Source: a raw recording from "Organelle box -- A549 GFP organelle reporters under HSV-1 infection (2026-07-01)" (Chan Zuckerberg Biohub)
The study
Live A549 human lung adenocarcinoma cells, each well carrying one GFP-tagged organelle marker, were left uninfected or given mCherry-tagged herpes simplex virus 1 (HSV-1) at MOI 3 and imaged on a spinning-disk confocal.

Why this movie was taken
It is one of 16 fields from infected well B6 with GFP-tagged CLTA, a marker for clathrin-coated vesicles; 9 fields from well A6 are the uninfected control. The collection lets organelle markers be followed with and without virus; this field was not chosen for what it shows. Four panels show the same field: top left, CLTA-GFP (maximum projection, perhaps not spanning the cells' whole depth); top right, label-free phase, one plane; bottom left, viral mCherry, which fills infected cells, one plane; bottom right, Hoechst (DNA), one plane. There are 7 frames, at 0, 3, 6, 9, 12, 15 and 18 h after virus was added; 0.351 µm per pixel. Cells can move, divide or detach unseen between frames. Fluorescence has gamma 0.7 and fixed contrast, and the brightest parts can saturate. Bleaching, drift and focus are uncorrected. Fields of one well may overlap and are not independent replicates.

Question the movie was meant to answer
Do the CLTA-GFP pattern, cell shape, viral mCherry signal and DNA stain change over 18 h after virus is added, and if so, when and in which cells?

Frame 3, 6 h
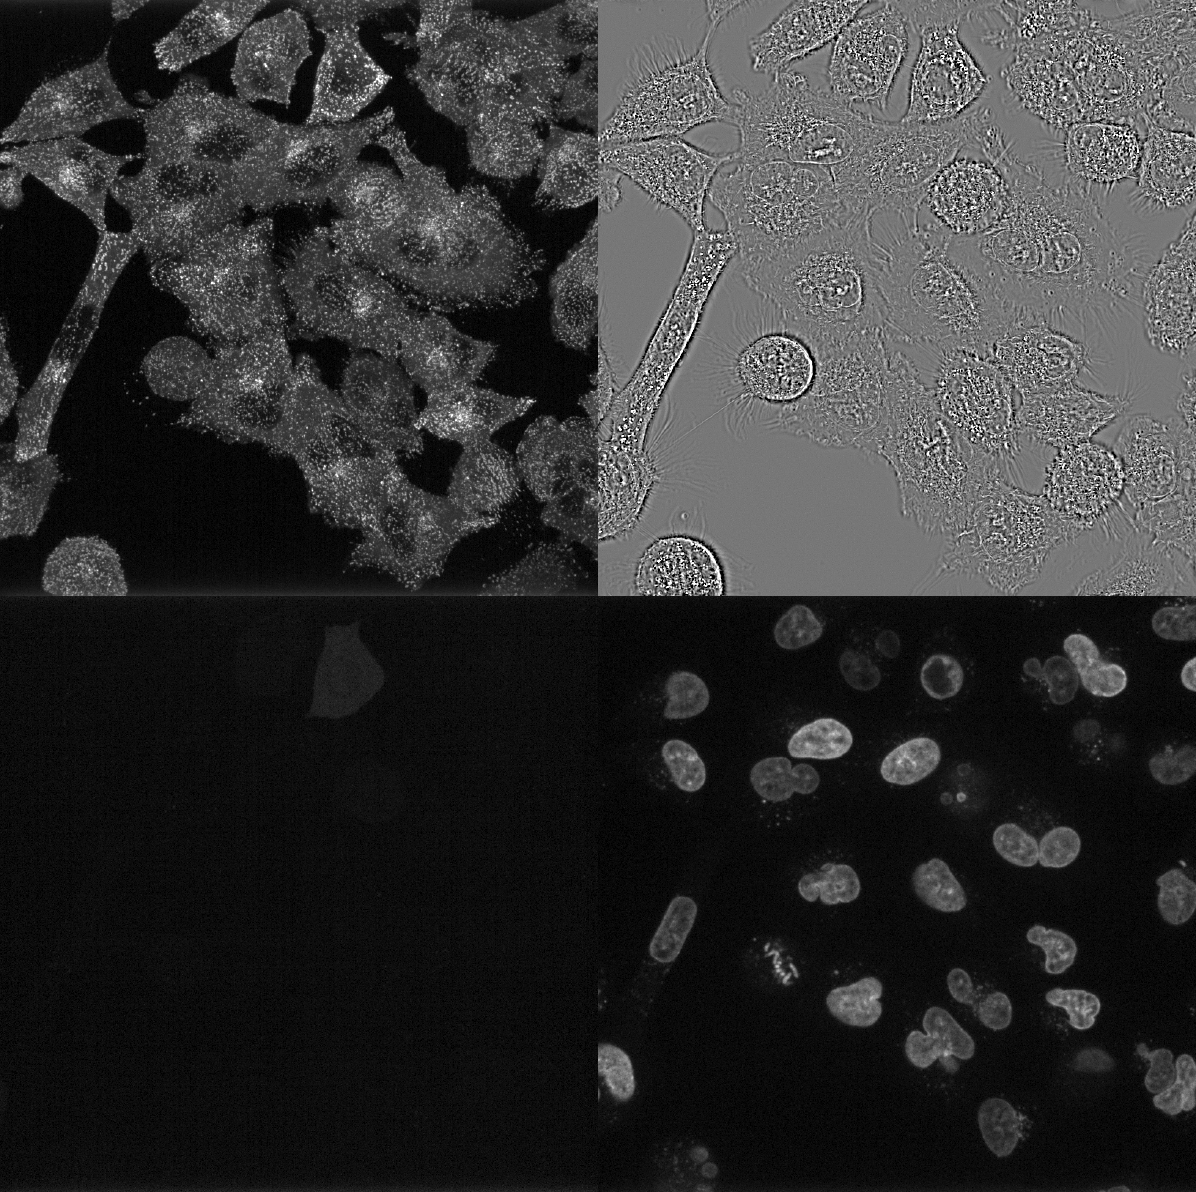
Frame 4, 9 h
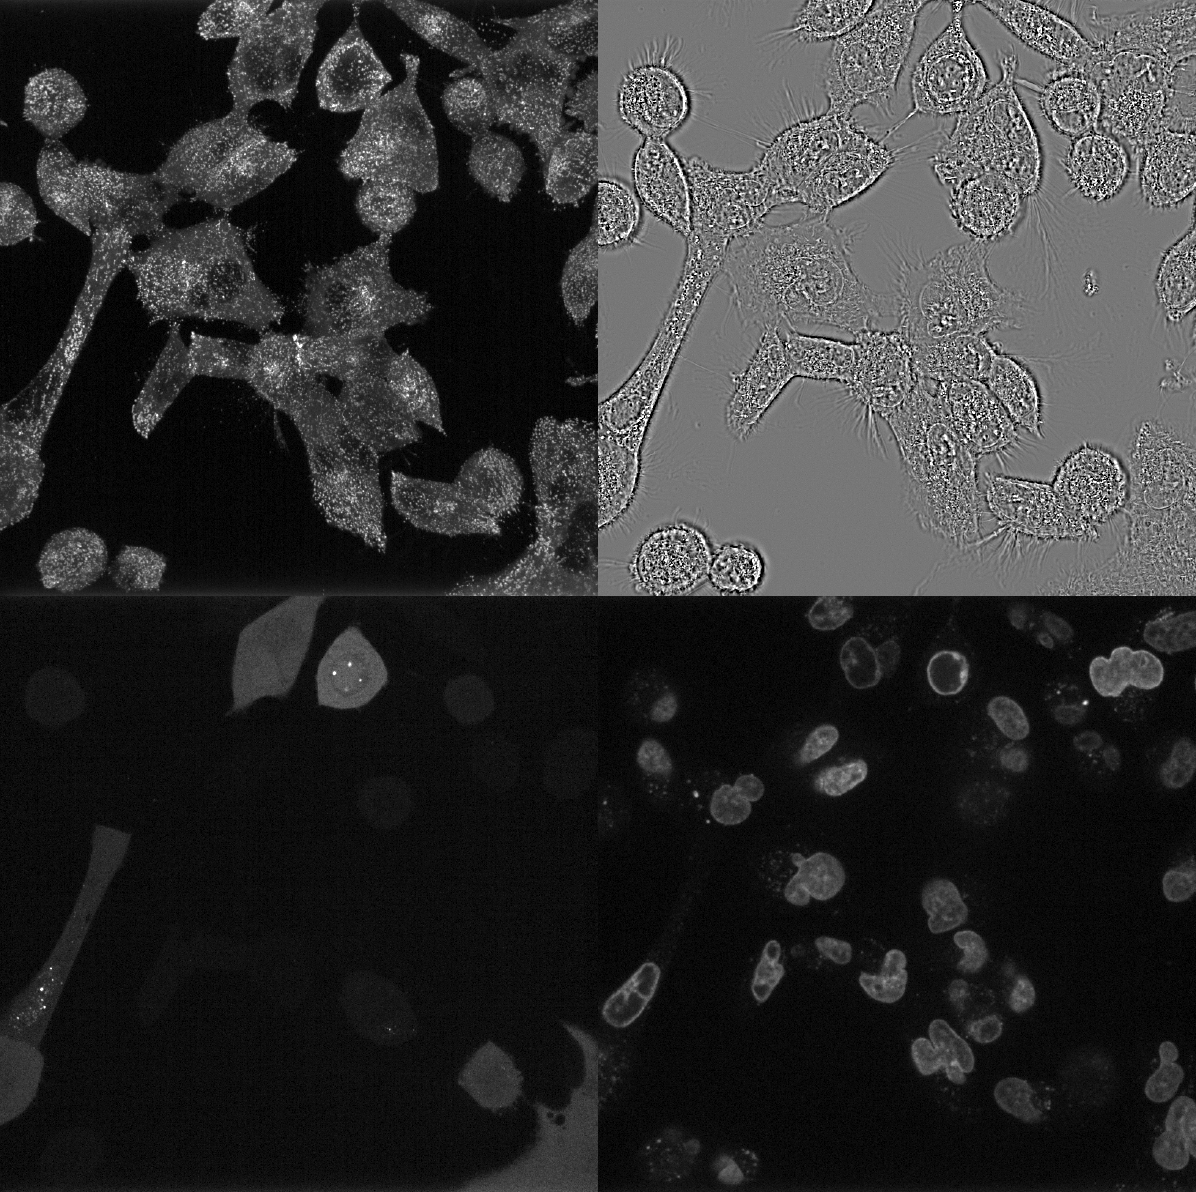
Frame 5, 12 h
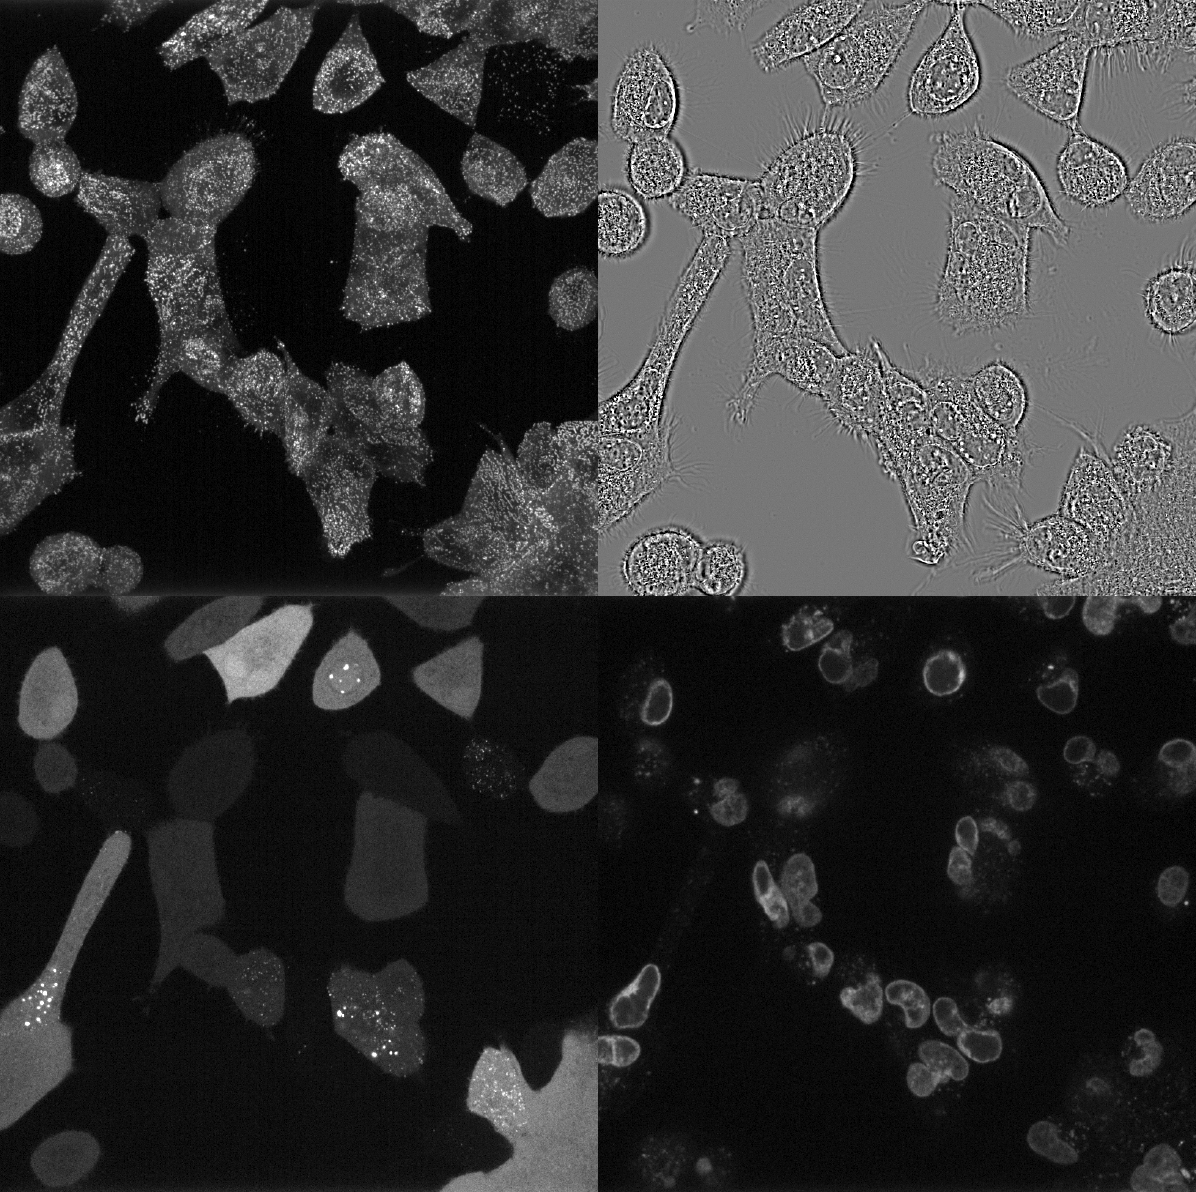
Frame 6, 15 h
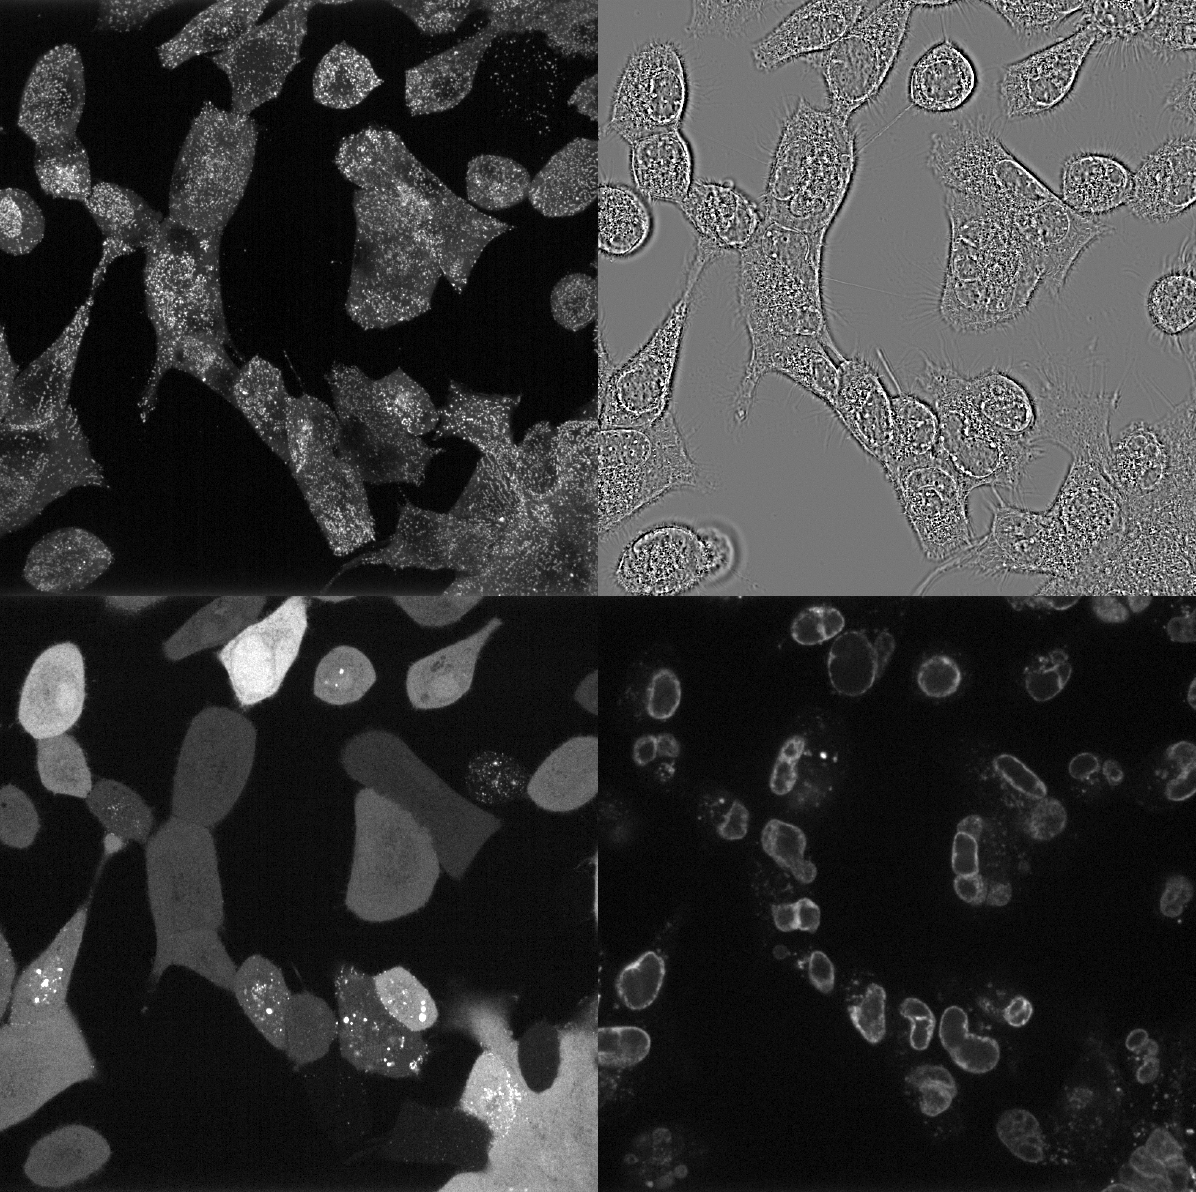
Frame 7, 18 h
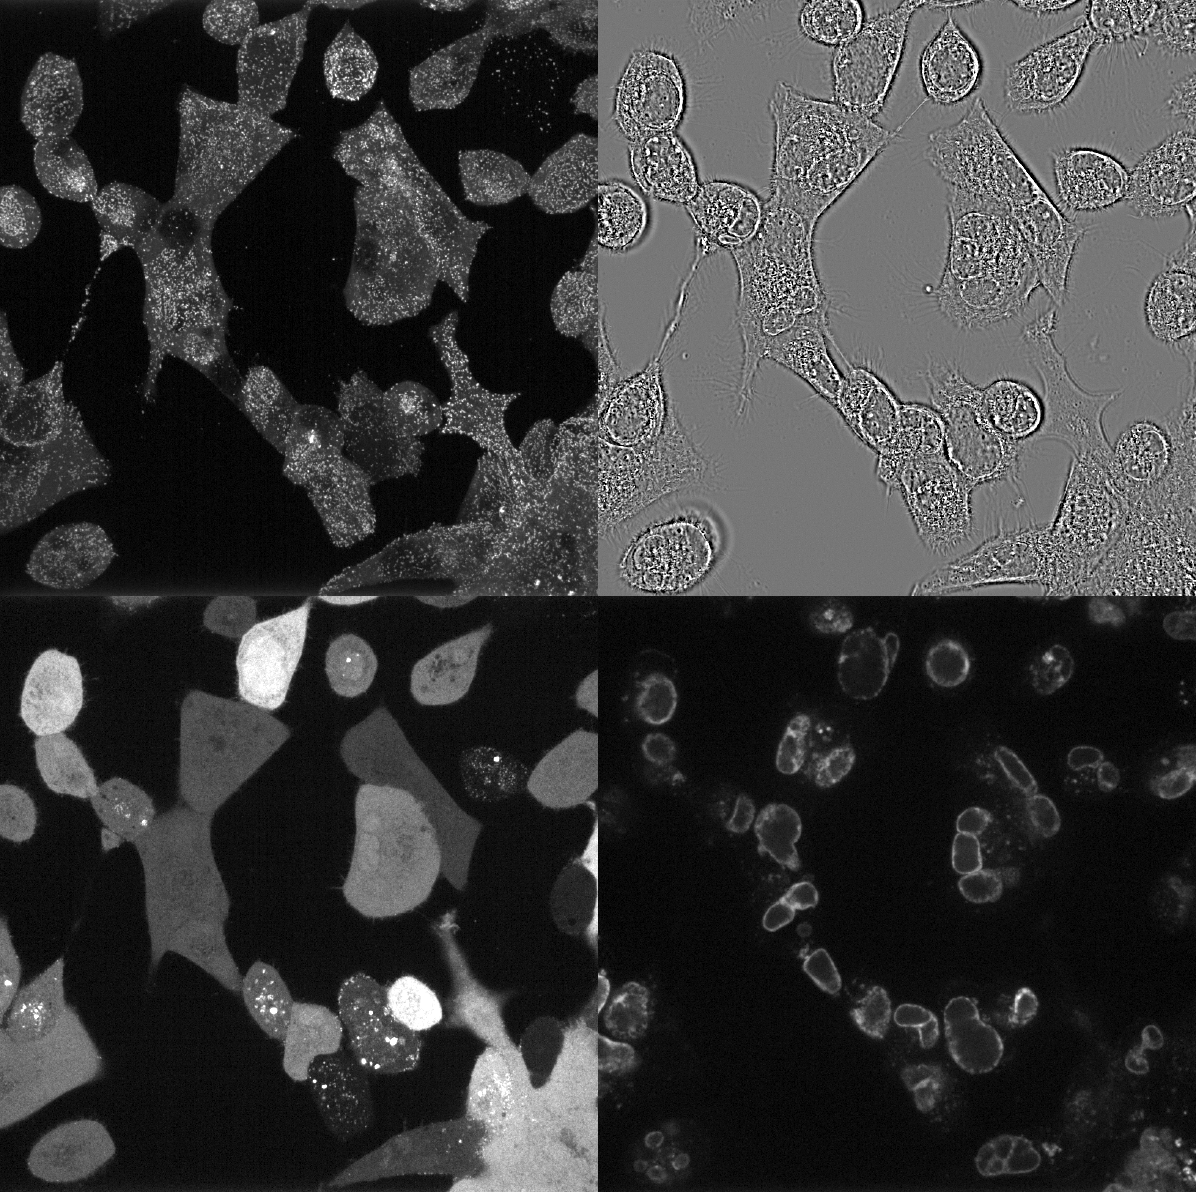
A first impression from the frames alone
Some cells show mCherry puncta before, or without, much diffuse reporter. Frames: the right-hand cell is mostly fine puncta at 12 h with little diffuse mCherry. At 15–18 h it has some diffuse signal and one larger spot. A cell below the foci-rich group goes from almost dark at 15 h to punctate at 18 h. Neighbouring cells follow the opposite course, smooth diffuse signal with no foci. Inference: there may be two kinds of reporter-positive cell. Some may make the reporter, and others may first collect virions or debris from lysing neighbours in endosomes. Early degradation or autophagy of the reporter is an alternative.

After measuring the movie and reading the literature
Red glow is never clearly later than specks
Some herpes-infected lung cells show bright red specks over a weak red glow, but in ten such cells whose order could be judged the glow came up before the specks (three) or in the same 3-hour frame (seven), never after, so the idea that cells first collect red material and only later make it is not supported.

What the specks are, and where their mCherry came from, is untested: there is no lysosome or capsid label and no inhibitor. What can be tested is the order of events.

The first reader saw two cells whose viral mCherry was specks over little even fill, and proposed that such cells collect virions or debris before making reporter. The specks are real; that order is not seen.

The right-hand cell is the clearest. It looks black at 9 h at display contrast, yet after linearising and subtracting background it has even red signal of 6.7 units. Of 872 reporter-free cell discs, none exceeds 3.4. It has no puncta then; its own later puncta, scaled down to match and added to that frame, would give about nine detections. Sixteen puncta appear at 12 h. A smooth neighbour began at 9.1 and reached 247; the speckled cell reached 49. The lower cell shows nothing at 12 h, then weak diffuse signal and four puncta together at 15 h.

In 11 hand-picked punctate cells from four fields of one infected well, diffuse came first in 3 of 10 that could be judged (one marginal), both appeared in the same 3 h frame in 7, and puncta came first in 0. The 11th, with a few dots at 18 h beside a very bright cell, and one untraced cell in the main field cannot be decided. Two uninfected fields show only weak, early dots that do not grow.

Several findings limit this. Most cells do not resolve order within 3 h. mCherry is one plane, so puncta outside it could be missed at 9 h, and image shrinking can hide faint ones. The trend for puncta to be rarer in brighter regions is partly built into the criterion and fails in the dimmest bin at 12 h; several cells have both, so two classes are not shown. Chromatin is pushed to the rim in the right-hand nucleus, but not clearly in the lower one. Puncta did not consistently match clathrin or Hoechst dots. No projection or averaging of mCherry was involved, and gamma was undone, so display alone does not explain the result.

I favour infected cells with slow or late expression whose own mCherry gathers in lysosome-like bodies or clusters. That is inference. The nearest paper opened, PMC13399571, shows expressed mCherry in LC3B-positive puncta without virus; varied HSV-1 reporter onset is also known (PMC5671993). What remains new is at most its occurrence in dim HSV-1-infected A549 cells. Uptake on top of a cell's own infection is not excluded. The record gives no paper or construct.

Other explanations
1. Uptake of virions or debris before the cell makes reporter (first reader), as main cause: about 5%. Against: puncta first in 0 of 10 judgeable cells. For: two undecidable cells (B_6_13 at 18 h; main field near 300,453 at 12 h); 7 same-frame cells could hide it inside 3 h.
2. Uptake added to the cell's own infection: about 15%. Not excluded by any measurement here.
3. Assembly or capsid clusters of an mCherry-tagged viral protein: about 10%. For: construct unknown. Against: record says signal fills cells, and most of the brightest cells lack foci.
4. Autofluorescent lysosomes or lipofuscin: about 3% for strong puncta. Control dots are weak, mostly at 0 h, and do not grow.
5. Focus or single-plane effect: about 2% for the whole pattern, since diffuse stays low over three frames. But it could have hidden puncta at 9 h, which weakens the diffuse-first cells.
Two discrete kinds of cell: not shown; three main-field cells have both puncta and strong diffuse.

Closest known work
Nearest opened: PMC13399571 (keyword passages): mCherry expressed in HeLa and HepG2 forms puncta that colocalise with LC3B. Same: puncta of a cell's own mCherry in human lines. Differs: plasmid, no virus. Left as new: only its possible occurrence during HSV-1 infection of A549, in dim cells, with the nature of the puncta untested.
PMC9278655 (keyword passages): mCherry aggregates in transfected neurons, and cites lysosomal accumulation of mCherry (Laviv 2016, not opened). No virus.
PMC5671993 (keyword passages): HSV-1 mCherry-NLS; onset differs by more than 3 h between cells at MOI 5. Vero cells, nuclear reporter; no puncta in passages read.
PMC6570482 (keyword passages): single-cell HSV-1 variability, rare abortive infection, late cytoplasmic ICP4 foci. Fusion protein.
PMC7948757 (keyword passages): dual reporter stages single infected cells; gC-mCherry fusion.
PMC12716837 (keyword passages): eYFP-VP26 and gM-mCherry puncta as virus particles or vesicles.
PMC3116869 (abstract only): PRV mRFP-VP26 gathers in nuclei.

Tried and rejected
- My first draft counted the mid cell and a B_6_3 cell as diffuse-first. Withdrawn: the mid cell already has 2-3 spots at 9 h outside the first disc, and the B_6_3 cell at 9 h (2.5) is within the null.
- Absolute-contrast spot count counts noise in bright cells; replaced by contrast-relative.
- First ellipses were off-centre for the right-hand cell at 12 h; replaced.
- Puncta versus CLTA-GFP or Hoechst with shifted controls: inconclusive.
- The mid trace loses pixels to the GFP mask after 12 h.
- Main-field hits near (563-585,19) at 18 h not followed.
- Cells were picked by hand because they were punctate; not an exhaustive census.
- Not possible here: LAMP1/LC3/capsid labels, translation block, mixing with uninfected cells, shorter intervals.

